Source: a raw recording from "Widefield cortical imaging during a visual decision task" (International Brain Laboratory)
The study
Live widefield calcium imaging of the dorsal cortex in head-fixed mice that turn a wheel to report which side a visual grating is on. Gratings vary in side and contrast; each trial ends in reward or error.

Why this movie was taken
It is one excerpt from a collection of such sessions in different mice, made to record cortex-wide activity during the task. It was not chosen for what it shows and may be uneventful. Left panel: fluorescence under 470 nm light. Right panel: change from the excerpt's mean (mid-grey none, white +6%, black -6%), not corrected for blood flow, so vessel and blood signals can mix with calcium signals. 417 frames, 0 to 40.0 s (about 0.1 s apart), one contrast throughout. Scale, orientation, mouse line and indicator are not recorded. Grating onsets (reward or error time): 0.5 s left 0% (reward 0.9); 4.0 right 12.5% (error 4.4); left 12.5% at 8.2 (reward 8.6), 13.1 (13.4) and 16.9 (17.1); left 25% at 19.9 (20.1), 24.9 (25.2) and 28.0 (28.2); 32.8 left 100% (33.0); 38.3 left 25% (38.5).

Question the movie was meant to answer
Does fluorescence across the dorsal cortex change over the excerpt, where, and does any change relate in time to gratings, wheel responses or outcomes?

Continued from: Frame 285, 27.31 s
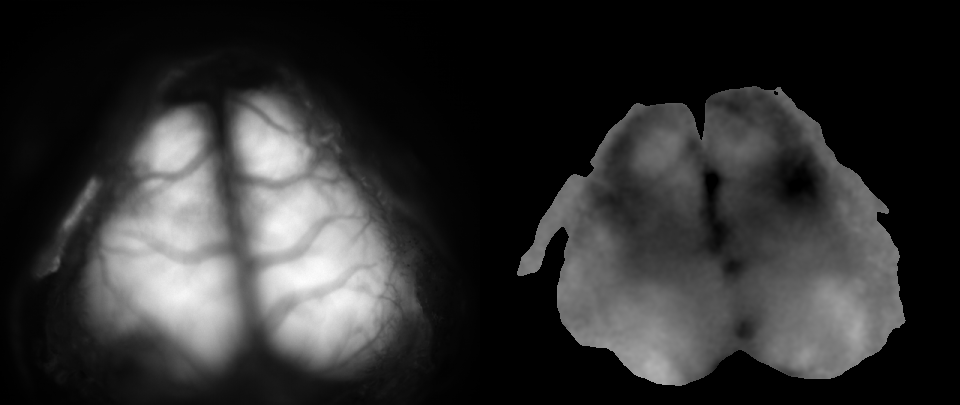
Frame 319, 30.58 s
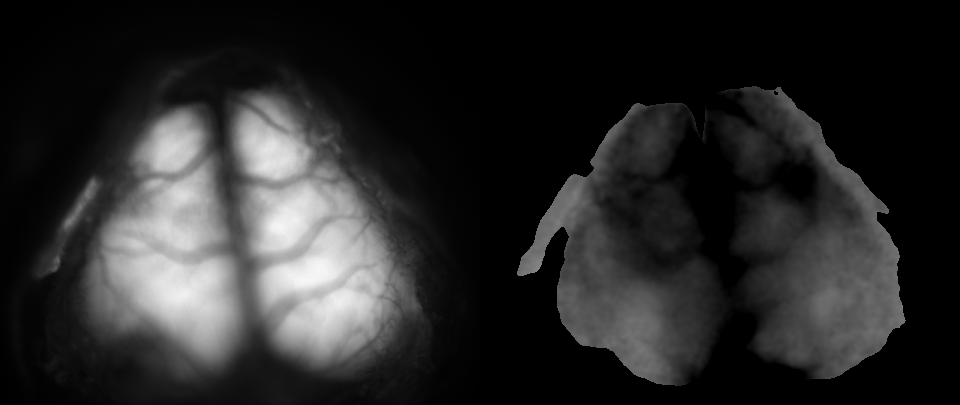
The cortex again engages late after reward, then disengages first in retrosplenial cortex and one frontolateral site, with no focal visual response to the left 25% grating. Just before onset, at 27.88 s, a lateral visual patch in the hemisphere without the shaded corner stands out against low frontal and central cortex, so it is not stimulus-evoked; by 28.37 s it is only a faint remnant. By then the sinus has flipped positive and fine veins have brightened with it, so brain motion around the response or reward probably adds to the general recovery.

In the shaded-corner hemisphere, frontolateral cortex rises as posterolateral cortex dips at 28.94 s, perhaps a one-sided sensorimotor shift. The broad rise then climbs about 2.4% to a peak near 29.7 s, 1.5 s after reward. It starts from a lower level because fluorescence has drifted down by nearly 0.1% per second, probably bleaching or slow blood change, so its low height does not mean weaker activity.

At 30.00 s paired retrosplenial bands dip while the sinus stays relatively lighter, which favours reduced firing, and a frontolateral spot in the hemisphere without the shaded corner falls with them. By 30.58 s nearly all cortex is low, but the sinus and veins fall furthest, so motion or blood probably dominates this later drop.

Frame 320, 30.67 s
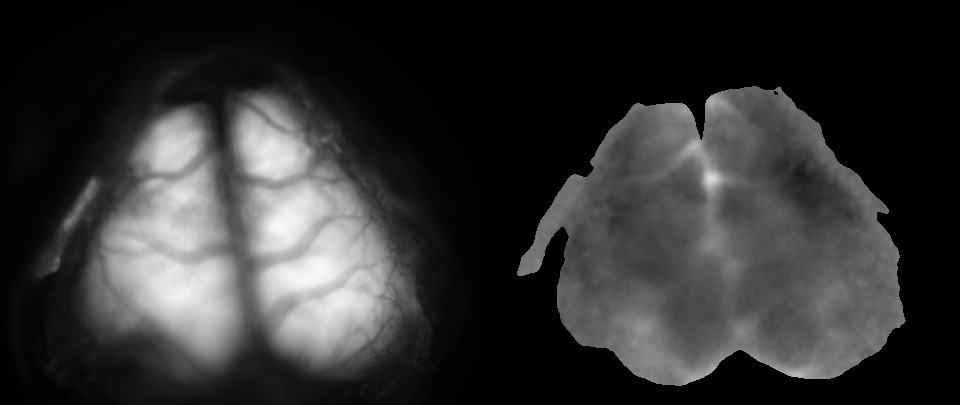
The brain probably shifts abruptly again, undoing most of the previous frame's deep low rather than starting a new burst of firing. Within 0.1 s the anterior sinus and the frontal veins draining into it go from far below their means to above them, most strongly where they join. These vessels contain no neurons, and blood cannot clear from them that fast. This supports the earlier reading that motion dominated the drop at 30.58 s, and makes blood volume the weaker explanation.

With the shift removed, most cortex still sits modestly below its mean, so quieter firing or slower blood inflow probably remains underneath. Paired retrosplenial areas stay low beside a lighter midline, as does frontolateral cortex in the hemisphere without the shaded corner, while posterolateral cortex opposite is nearer its mean. The flip comes 2.5 s after reward and 2.1 s before the next grating, so spontaneous posture or licking movement is likelier than a task event.

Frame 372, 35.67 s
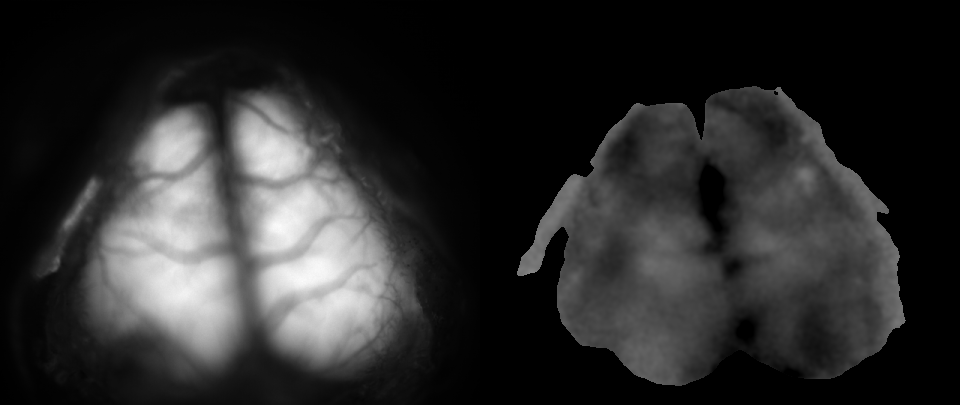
Paired central, probably limb sensorimotor, areas become strongly active and then fall quiet before the left 100% grating. The shaded-corner hemisphere leads from about 30.9 s, and its counterpart joins from 31.7 s and peaks near +6% by 32.3 s. Both cross vein boundaries while the sinus is strongly negative, so firing is likelier than motion or blood. Both then collapse by 32.8 s. Limb or postural movement probably drove them, and its end fits the standard task, which requires a still wheel before each grating [PMC8137147]. The midline falls deeply at 31.44 s.

One frame after onset, at 32.88 s, paired retrosplenial areas step up by about 1.5 to 2%, before reward and while the sinus is still strongly negative, so this is probably a neuronal response to the grating or an onset cue. At 32.98 to 33.08 s a small patch of visual cortex rises about 0.8% above its surround in the hemisphere without the shaded corner, with no match opposite. This may be the contralateral visual response, but other moments vary almost as much. The sinus flips at 33.08 s, suggesting movement.

Cortex is raised only modestly at 34.04 s. By 34.81 s central and parietal areas outlast frontal cortex. The posterior midline plunges at 35.38 s, and nearly all cortex is low by 35.67 s. The sinus darkens with it, so motion or blood probably contributes.

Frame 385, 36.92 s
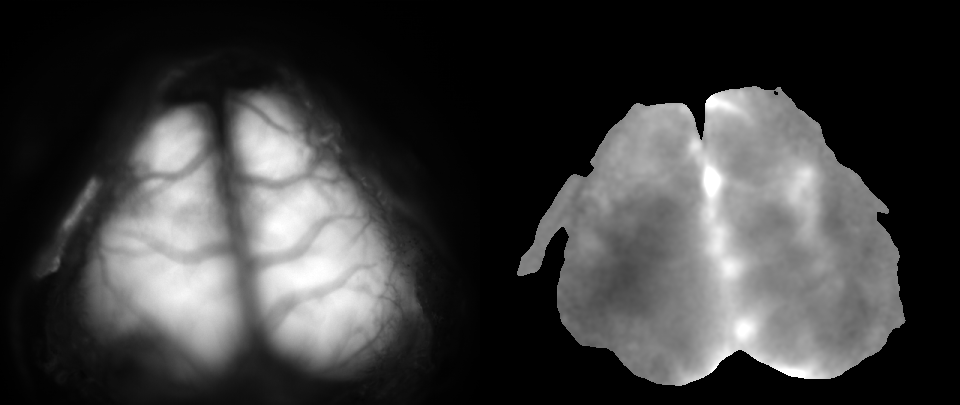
The cortex passes through a quiet spell and then re-engages across both hemispheres with no task event to drive it: the last reward was almost 4 s earlier and the next grating is not due until 38.3 s. Posteromedial, probably retrosplenial, cortex falls with the sinus at 36.06 s and has recovered by 36.35 s. That is too brief for blood flow alone, so a lapse in firing or a brain shift is likelier; unlike at 30.00 s, no lighter midline separates the two. Paired central, probably limb sensorimotor, areas then become the lowest cortex, while rounded frontal and posteromedial areas are relatively spared.

Nearly all cortex climbs from below its mean at 36.54 s to near or above it by 36.73 s. The sinus, posterior edges and a frontal vein overshoot by 36.92 s, so motion probably inflates this rise. A small frontolateral focus in the hemisphere without the shaded corner, lost at 36.35 s, returns and extends backward, perhaps orofacial or forelimb activity. The opposite centrolateral area stays low, so local firing differences persist underneath.

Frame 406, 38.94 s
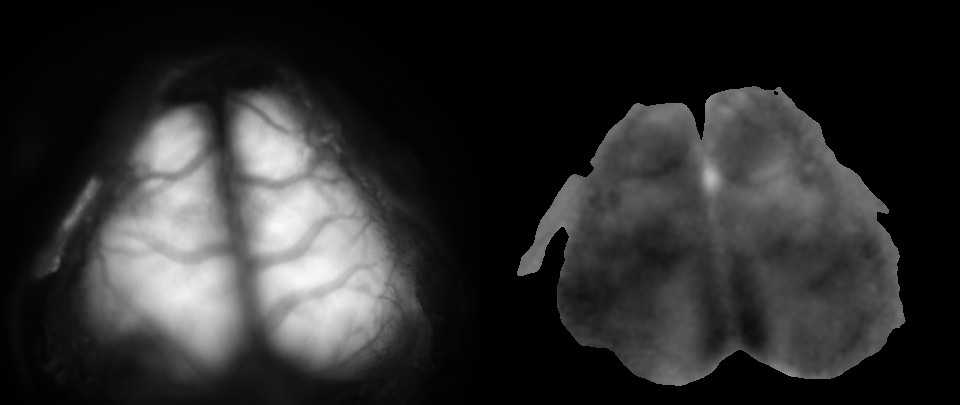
The cortex goes through a sensorimotor bout before this left 25% grating, shows a retrosplenial rise at its onset, then becomes quiet around the outcome without a focal visual response. Paired frontolateral, probably limb or orofacial, areas are active at 37.60 to 37.88 s, more strongly in the shaded-corner hemisphere. No grating or reward coincides, so spontaneous limb or facial movement is the likeliest driver.

By 38.27 s frontal and central cortex has fallen while probable visual cortex stays relatively raised on both sides. This is essentially at onset, too early for an evoked response, and visual cortex is lower by 38.65 s. At 38.37 to 38.46 s posteromedial, probably retrosplenial, cortex rises by about 2% on both sides, before the 38.5 s reward and before the sinus turns positive, as after the right 12.5% and left 100% gratings. A shared onset cue or preparation for the turn fits better than the side or contrast of the grating. The sinus flips positive by 38.56 s, probably through movement-linked brain motion.

At 38.94 s, 0.4 s after reward, paired retrosplenial bands darken beside a lighter midline, and central areas are also low. Reduced firing is likely, with blood inflow possibly contributing. Retrosplenial dips therefore do not only mark the end of post-reward engagement.

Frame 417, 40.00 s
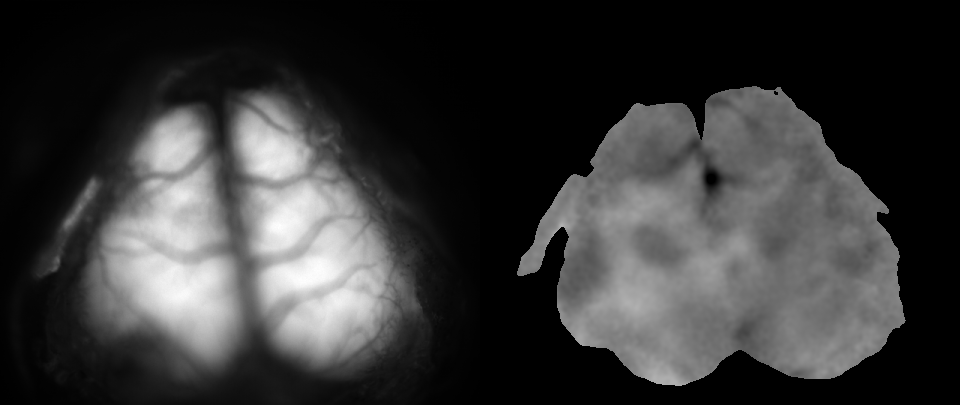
The cortex recovers from its post-reward low to a broad rise about 1.5 s after reward, the lag seen in earlier trials. It climbs by about 3%, from well below the mean at 39.13 s to near or slightly above it by 39.81 s. The sinus saturates with the first step, then turns strongly negative anteriorly at 40.00 s, so brain motion, perhaps from licking, probably distorts part of this.

Local activity differs underneath. Paired central, probably limb sensorimotor, areas stay low longest, while a frontolateral focus in the hemisphere without the shaded corner, perhaps orofacial or forelimb, is active from 39.33 to 39.62 s. The retrosplenial dips vanish by 39.13 s, return on both sides at 39.62 s and largely clear by 39.81 s. That is too brief for blood flow, so I now favour repeated lapses in synchronous firing over the blood inflow I allowed at 38.94 s.

Across the ten gratings, visual cortex gave at most a faint one-sided rise, to full contrast. Retrosplenial cortex rose relative to visual cortex around onset on every trial but the first, clearly after onset and before the outcome on four. Movement or arousal probably explains most of the larger changes.

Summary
Cortical neurons admit calcium when they fire, and the indicator reports the pooled activity of cell bodies and neurites across both hemispheres. Uncorrected blood absorption and brain motion are mixed in, and mean fluorescence drifts down by about 3% over the excerpt, probably bleaching or slow blood change. Area names here are inferred from position.

The cortex moved repeatedly between broad engagement, quiet and local activity. About 1.2 to 1.9 s after each reward it reached a broad peak (as at 15.10, 18.56, 22.02 and 26.92 s), then fell; later peaks look lower largely because of the drift. Around most grating onsets probable retrosplenial cortex rose on both sides. Local activity also arose outside trials: a posterior burst at 7.12 to 7.98 s, paired central, probably limb sensorimotor, patches from 30.9 to 32.4 s, and frontolateral patches at 37.60 to 37.88 s. Retrosplenial cortex also dipped bilaterally and briefly, as at 10.48, 19.71 and 38.94 s. The sinus and veins reversed within single frames (19.13 to 19.23 s, 30.58 to 30.67 s), which probably marks brain shifts; similar flips occurred near outcomes, sometimes just before reward (17.02 s), so turning fits better than reward alone. Movement and arousal are the likeliest common drivers.

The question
Yes: fluorescence changes across frontal, central, retrosplenial and posterior cortex, and two changes follow task timing. First, retrosplenial cortex rose relative to visual cortex around nine of ten onsets, more consistently than chance timing would give. On four (4.23, 13.27, 32.88 and 38.37 s) the rise clearly began after onset and before the outcome; at 16.9 and 19.9 s it began slightly earlier. Side and contrast made no obvious difference, so a tone played at onset, as in the standard task [PMC8137147], or preparation to turn is as likely as vision. Second, cortex rose about 1.5 s after rewards, on average about 1% above its level at 0.5 to 1.0 s after reward, and not after the single error. Licking, arousal, or the grating disappearing 1 s after reward in the standard task could cause this.

A focal visual response was at most faint: after the 100% left grating a small patch in one visual cortex rose 0.8% above its surround at 32.98 to 33.08 s. That is a single event, and a larger local change spanned the zero-contrast onset. Visual cortex was often changing before onset, as at 8.17 s. Without wheel traces, video or blood correction, stimulus, movement and outcome cannot be fully separated.

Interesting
1. Posterior cortex ignited within 0.1 s at 7.12 s, over a second before a grating, then activity retreated toward the lateral visual border by 7.98 s. This could be a spontaneous or arousal-linked event spanning retrosplenial and visual areas. I am fairly confident it is neuronal, but unsure of the cause. Retinotopic mapping, pupil and face video, and simultaneous electrophysiology would test it.

2. Retrosplenial cortex rose at onsets yet also dipped on both sides (10.48, 19.71, 30.00, 38.94 and 39.62 s), often leaving the midline lighter and clearing within about 0.2 s. It may switch between synchronous engagement and lapses in firing; my confidence is moderate. Trials with tone or grating alone, interleaved 405 nm frames, motion tracking and retrosplenial recordings would separate cue, vision, blood and motion.

3. Paired central areas were active before the 100% grating, the shaded-corner hemisphere leading from 30.9 s and the other strong by 32.3 s, and both went quiet by onset. This may be limb movement that ended before the enforced still period [PMC8137147]. I am confident of the activity, but its behavioural meaning is a guess. Wheel and paw tracking and many trials aligned to movement would test it.

